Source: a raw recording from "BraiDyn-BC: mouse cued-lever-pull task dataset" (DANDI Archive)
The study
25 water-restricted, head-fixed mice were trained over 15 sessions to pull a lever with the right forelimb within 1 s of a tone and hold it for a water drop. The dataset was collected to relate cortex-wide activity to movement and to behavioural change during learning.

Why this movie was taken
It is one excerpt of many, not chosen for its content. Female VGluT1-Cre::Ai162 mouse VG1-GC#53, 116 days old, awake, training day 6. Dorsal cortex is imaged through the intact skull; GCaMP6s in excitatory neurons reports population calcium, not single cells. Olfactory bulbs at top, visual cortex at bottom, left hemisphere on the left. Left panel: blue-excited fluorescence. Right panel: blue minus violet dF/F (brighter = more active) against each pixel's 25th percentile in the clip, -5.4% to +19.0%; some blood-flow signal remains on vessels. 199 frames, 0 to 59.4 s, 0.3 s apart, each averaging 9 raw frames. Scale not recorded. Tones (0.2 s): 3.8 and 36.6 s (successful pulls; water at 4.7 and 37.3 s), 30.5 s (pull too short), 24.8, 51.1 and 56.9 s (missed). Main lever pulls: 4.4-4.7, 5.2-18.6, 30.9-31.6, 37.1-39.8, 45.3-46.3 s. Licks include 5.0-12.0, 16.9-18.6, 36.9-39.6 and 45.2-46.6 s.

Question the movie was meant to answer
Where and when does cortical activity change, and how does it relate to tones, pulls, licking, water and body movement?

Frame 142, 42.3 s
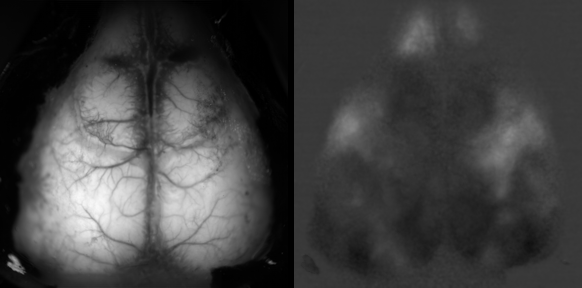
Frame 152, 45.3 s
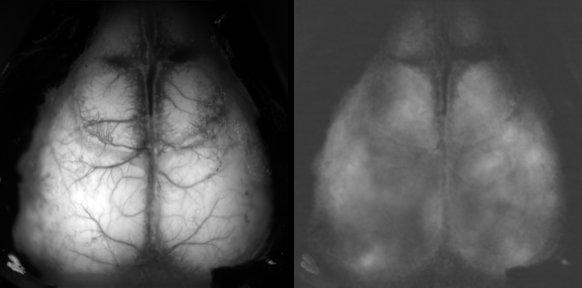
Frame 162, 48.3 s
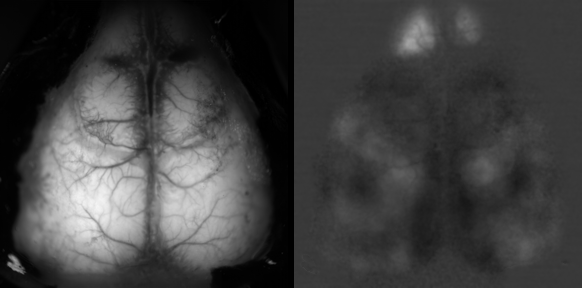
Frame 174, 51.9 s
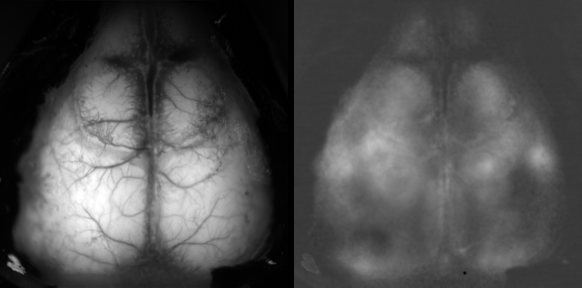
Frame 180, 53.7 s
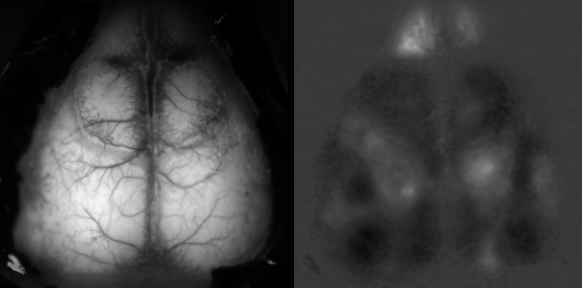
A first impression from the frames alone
Posterior cortex fires one synchronous burst during stillness, behind a sharp front border and around a silent island in left visual cortex. At 48.9 to 49.2 s excitatory neurons across posterior cortex brighten together while frontal and somatosensory cortex lie below baseline. The front edge is abrupt and nearly straight across both hemispheres. A compact island in left visual cortex stays dark inside the burst, with no equally clear partner on the right. Notes report no listed event or strong body movement, and the signal collapses within about a second. Surface vessels stay dark within the active region, so a vessel-edge artefact is a poor explanation. A retinotopic response to unplanned light, a spontaneous posterior event or an eye movement could each produce it. The silent island suggests that one part of the visual map was not recruited or was suppressed.

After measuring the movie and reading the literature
Resting visual cortex shows brief two-sided bursts
While a mouse sat still in the dark, the visual areas on both sides of its brain brightened together for about half a second; the same mouse did this several times in a minute a week later, and the supposedly silent island did respond, but faded sooner.

The decisive test, eye and face video at full frame rate, could not be run, so cause is untested.

What is seen: at 48.9 s visual and posterior retrosplenial cortex of both hemispheres brightened by about 10 points within one 0.3 s frame while anterior cortex barely moved. It is the only such step in this clip. The blue panel alone shows +10.1%, so subtracting violet did not create it. Reconstructed violet mostly falls in posterior cortex, with small rises of about one point at a dim right edge and in left frontal and somatosensory regions. Averaging nine raw frames and sampling at 0.3 s broadens the event and hides any travelling order; clipping underestimates peak and trough. A 0.19 pixel shift could change posterior brightness by only 0.5-2%.

The 'silent island' is not silent: it rose 9.4 points, more than two neighbouring parts of left visual cortex. It still stands out more than at any other time in the clip, partly because it started lower and rose less than its annulus. That weak onset was absent on the left in 8 of 8 day-13 events. What does recur is sooner fading of the V1 core: 9 of 9 events in each hemisphere. Ordinary peaks do not show it uniformly. The differences are often small, all events come from one mouse, and a quicker V1 response could explain them. The front border is graded.

Repeats: 2 of 2 awake movies of this mouse, 1 and 8 events, of which 1 and 3 pass 5 robust SD. Four other movies, three other awake mice and this mouse anaesthetised, have none at that level. The one looser match in #130 came during movement.

Quietness: the main event is in a low-load bin, but one event proves nothing (p 0.31). Day 13 has 6 of 8 at or below median load (p 0.03, uncorrected). Four of eight precede a tone by 0.9-2.4 s (p 0.025, uncorrected). Tones require pull-free waiting, so the two are confounded.

The map matches this mouse's visual network outside bursts, 0.91 with day-13 burst frames removed. With work done in darkness behind a light shield, I favour a strong, internally generated event of an ordinary network (55%). Saccade-linked activity is the main rival (25%). Largest image displacement coincides with the burst, but displacement follows brightness in all six movies, so it does not prove a twitch.

Nearest print is visual-retrosplenial 5-Hz bouts (PMC12894671). Only the core's sooner fading is left as possibly new.

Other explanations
1. Saccade-linked activity, about 25%, possibly the trigger of the above. For: V1 responds to saccades even in TTX-blinded mice, 3.1 saccades/min head-fixed. Against: nothing measured here; the event spans all visual areas plus posterior retrosplenial cortex. Untested.
2. Unlogged small movement, blink, startle or tone anticipation, about 12%. For: largest image displacement of the clip at frame 164, about 0.2 px; tone proximity. Against: load 0.2; displacement follows posterior-minus-anterior brightness in 6 of 6 movies including anaesthesia (r -0.67 to -0.90), as expected if registration estimated on blue images is biased by brightness. That bias is inferred, not shown.
3. Epileptiform event of GCaMP6 lines, about 4%. For: brief, large, bilateral, recurring. Against: those favour antero-lateral cortex; source authors report none in their animals; width 0.55-0.98 s in the main burst and the leading day-13 events, though 0.3 s frames broaden it.
4. Unplanned light, about 3%. For: resembles the anaesthetised flash average (r 0.81, two flashes only). Against: darkness and light shield. No light trace was available.
5. Vessel, blood-flow, projection or display artefact, about 1%. A 0.19 px shift predicts median 0.5%, 95th percentile 2.2% posterior change, not 10-19%; the unsubtracted blue panel shows the step.

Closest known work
Nearest: PMC12894671 (opened in passages). Awake mice, voltage imaging; bouts of 5-Hz oscillation in V1 with similar ones in retrosplenial cortex, spontaneous and evoked. Same: areas, wakefulness, sub-second scale. Differs: voltage, oscillation (not resolvable at 0.3 s), visual stimuli and drug. Left as new: only the sooner fading of the V1 core, in one mouse.
PMC9534749 (opened in passages): saccade responses in V1 with pulvinar input; possible trigger; no cortex-wide map.
PMC5604087 (opened in passages): epileptiform events; similar brevity and symmetry, different location.
PMC7758730 (opened in passages): 3-6 Hz widefield fluctuations linked to disengagement; global, not posterior-specific.
PMC5883328 (opened in passages): arousal affects V1 and LM differently; slow effects, not bursts.
PMC7096182 (not opened, abstract): ripple-related activity largest in retrosplenial cortex; no hippocampal signal here.

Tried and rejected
Head-jerk reading of the displacement: not accepted as independent evidence. Violet or background step of matching size: not found. Cross-mouse template correlation: unregistered, weak. Claim of repeats in other mice: withdrawn at the clip-relative threshold. General quietness claim: narrowed, significant only in the day-13 clip. Core-first decay as a rule of all visual activity: not supported. Left-before-right core timing: one event, not tested elsewhere. Saturation: 4% of posterior pixels clip white at frame 164 and about 8% clip black at 167-168, so peak and trough are underestimated. Nine literature searches found no core-first decay; the search covers titles and abstracts only.

